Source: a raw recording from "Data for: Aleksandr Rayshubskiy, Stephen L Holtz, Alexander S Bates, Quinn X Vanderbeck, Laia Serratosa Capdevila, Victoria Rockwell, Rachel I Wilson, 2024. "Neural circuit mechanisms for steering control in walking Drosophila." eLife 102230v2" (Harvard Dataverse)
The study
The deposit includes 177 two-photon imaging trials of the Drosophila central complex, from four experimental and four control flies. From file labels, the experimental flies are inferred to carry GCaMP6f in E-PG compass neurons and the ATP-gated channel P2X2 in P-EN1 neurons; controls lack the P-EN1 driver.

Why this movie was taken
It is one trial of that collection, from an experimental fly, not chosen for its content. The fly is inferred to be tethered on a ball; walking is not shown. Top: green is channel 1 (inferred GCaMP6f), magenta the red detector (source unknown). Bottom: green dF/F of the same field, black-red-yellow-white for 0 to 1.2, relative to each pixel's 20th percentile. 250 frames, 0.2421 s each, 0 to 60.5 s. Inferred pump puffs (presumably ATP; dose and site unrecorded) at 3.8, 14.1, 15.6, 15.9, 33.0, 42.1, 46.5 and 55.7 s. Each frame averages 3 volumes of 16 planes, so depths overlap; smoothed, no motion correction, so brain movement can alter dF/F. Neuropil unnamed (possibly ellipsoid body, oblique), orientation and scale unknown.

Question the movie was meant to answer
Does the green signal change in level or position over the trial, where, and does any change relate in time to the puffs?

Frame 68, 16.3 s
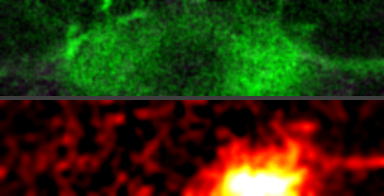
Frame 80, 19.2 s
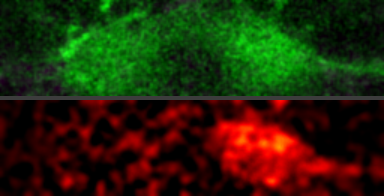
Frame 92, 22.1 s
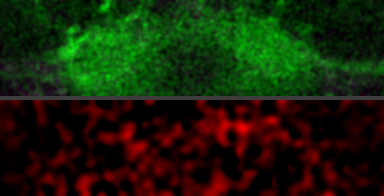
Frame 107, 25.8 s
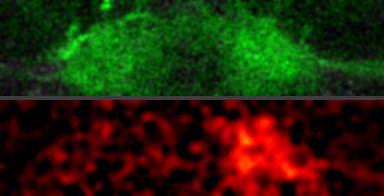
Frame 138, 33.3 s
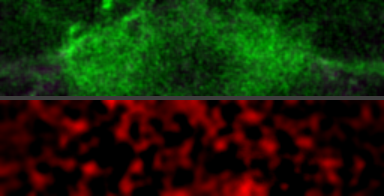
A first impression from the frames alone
The bump's return up the flank may depend on re-ignition of compass gain. Seen: after 33.0 s and 42.1 s the lower-edge activity moves back as the flank brightens (34.5 to 35.0 s, 44.7 to 44.9 s); in the second case the weight moves up in the same frame as the steep surge. After 46.5 s activity stays weak and is still weighted low at 48.4, 50.1 and 51.5-51.8 s, about five seconds. An upper and middle bump is clear again only around the surge near 53.5-55.2 s. At the end the activity is modest and the return incomplete. Inference: the stored or visually cued heading may be restored only when network gain, or walking drive, is high, while a weak bump stays where ATP left it. The return would then not be simple relaxation as ATP clears. The cases are few, and the jolt at 53.9 s shifts the apparent position.

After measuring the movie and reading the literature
Compass bump can return without brightening
After a puff pushes a fly's internal compass signal aside, it brightened during its fastest move back in only 2 of 9 usable cases from two flies, so brightening is not required for the return, although too few cases exist to rule out a weaker influence.

First, the limits. The decisive test, ball speed against return speed, cannot be run because walking is not in these files. The event-level test has only 9 usable puffs from two flies, and cannot exclude a moderate link.

The fly's compass is a bump of activity in E-PG neurons. Puffs push it to the lower edge of one flank, and the reader proposed that it climbs back only when the network brightens. One striking case is real: after 42.1 s the bump sweeps upward as it doubles in brightness, with under 1 px of residual motion in those frames.

The general pattern does not hold. Brightness rose across the fastest return step in 2 of 9 events, one of them doubtful. After 33.0 s the first upward step comes before the flare and the next as brightness falls. After 55.7 s the bump is brighter than after 42.1 s at the same delay, yet hardly returns. In fly17, the puff at 45.7 s is followed by a full return whose fastest step happens on a falling, faint signal, although brightness recovers as it completes. Return speed does not follow amplitude frame by frame in three movies, nor within events against a shift null (main p 0.88; fly17 p 0.39, two events only).

Results that count the other way: mean amplitude over 1.5-4.5 s correlates positively but not significantly with return (rho 0.38, p 0.31, N 9); three non-returning epochs were dim; an uncounted fly17 return (27.9 s) includes a small surge. The frame test excludes the dimmest frames, so it cannot test a low floor, and the absence of any speed-brightness relation also counts against my own turn account.

Time since puff does not predict speed, so relaxation is not the full story, though a first partial step near 1.1-1.6 s in three of three events may reflect ATP clearing and calcium decay (inference).

The source offers an ordinary explanation: compensatory turns at variable delay, with return in 40% of trials. E-PG amplitude rises with turning speed, so a bright return may be a fast turn. That is inference. The gain idea is already published for mouse head-direction cells.

Depth averaging, the clipped lower field and 0.24 s frames blur position and underestimate early speed, but do not make the puff-timed jump. Seen here: displacement, variable return, and returns without brightening. Untested: the cause.

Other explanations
(a) Gain-gated re-anchoring (the reader): about 8%. For: 42.1 s; poor returns after 46.5 s (main), 37.1 and 55.0 s (fly17) were dim. Against: 2 of 9 rises, no frame-wise relation, no return after the brighter 55.7 s. Needs dim-bump and ball-speed tests, not available. (b) Passive relaxation as ATP clears: about 15%. For: a first upward step near 1.1-1.6 s after 33.0, 42.1 and 46.5 s (3 of 3). Against: later timing is unequal (50% return at 2.4-3.2 s, 6.3 s, or never) and time since puff does not predict speed (rho 0.04 to 0.14). (c) Readout artefact, a decaying lower calcium patch with independent brightening above: about 10% as the whole account; calcium decay surely contributes early. Against: coherent upward sweep in frames 184-189. (d) Brain motion: about 2%; shift <1 px at 35 and 44.8 s, but 4-7 px at 44.0, 48.6 and 53.7 s.
Could processing produce it? Averaging 3 volumes and 16 planes mixes depths and blurs fast moves to 0.24 s; the field cuts off the bottom of the ring, so positions below about -25 deg are clipped in the main movie and early return speed is underestimated; the 20th-percentile baseline scales brightness per pixel. These can distort position and amplitude but do not by themselves create the puff-timed jump. The excerpt of one trial chosen from many limits the count.

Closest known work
Nearest: PMC10060160 (opened, matching passages): mouse thalamic head-direction cells; network gain covaries with the speed of realignment to a shifted cue, with a model in which gain controls reset speed. Same idea as the reader's; differs in species, cue shift instead of ATP jump, and sample size. What would be left as new is only a test of this in the fly after a stimulated jump, and here that test is not positive. PMC5440168 (opened, passages): fly E-PG bump amplitude rises with rotational velocity; no stimulated returns in what I read. PMC12279373 (opened, source, partly read): same preparation, returns attributed to compensatory turns. PMC12321575 (opened, passages): fly bump amplitude varies with cue informativeness; no stimulated return. PMC10881397 (opened, passages): ATP/P2X2 stimulation of PFL2 cells and goal steering; not the same test. Green et al. 2019, the original jump and return work cited by the source: not found by search, not opened.

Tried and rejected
Displayed dF/F panel not used for position (no motion correction). First registration crashed, redone in a check. Frame-wise regressions on amplitude, prior amplitude, rise and time: no positive relation; one nominal negative relation in fly19 (rise, rho -0.49, p 0.01, n 26), one of many tests and opposite to the claim. Pre-puff position for 15.9 s set by hand (45 deg), because earlier puffs had displaced the bump; that event is in the 9. Puffs at 3.8, 14.1 and 15.6 s had no measurable pre-puff bump or overlapped the next puff. Not counted as events: fly17 17.1 s (bump went the long way round), fly17 27.9 s (pre-puff bump already displaced) and all fly19 puffs (jump near 180 deg or ambiguous pre-puff position). Jolts as behaviour proxy: 2 of 9 followed by a surge.

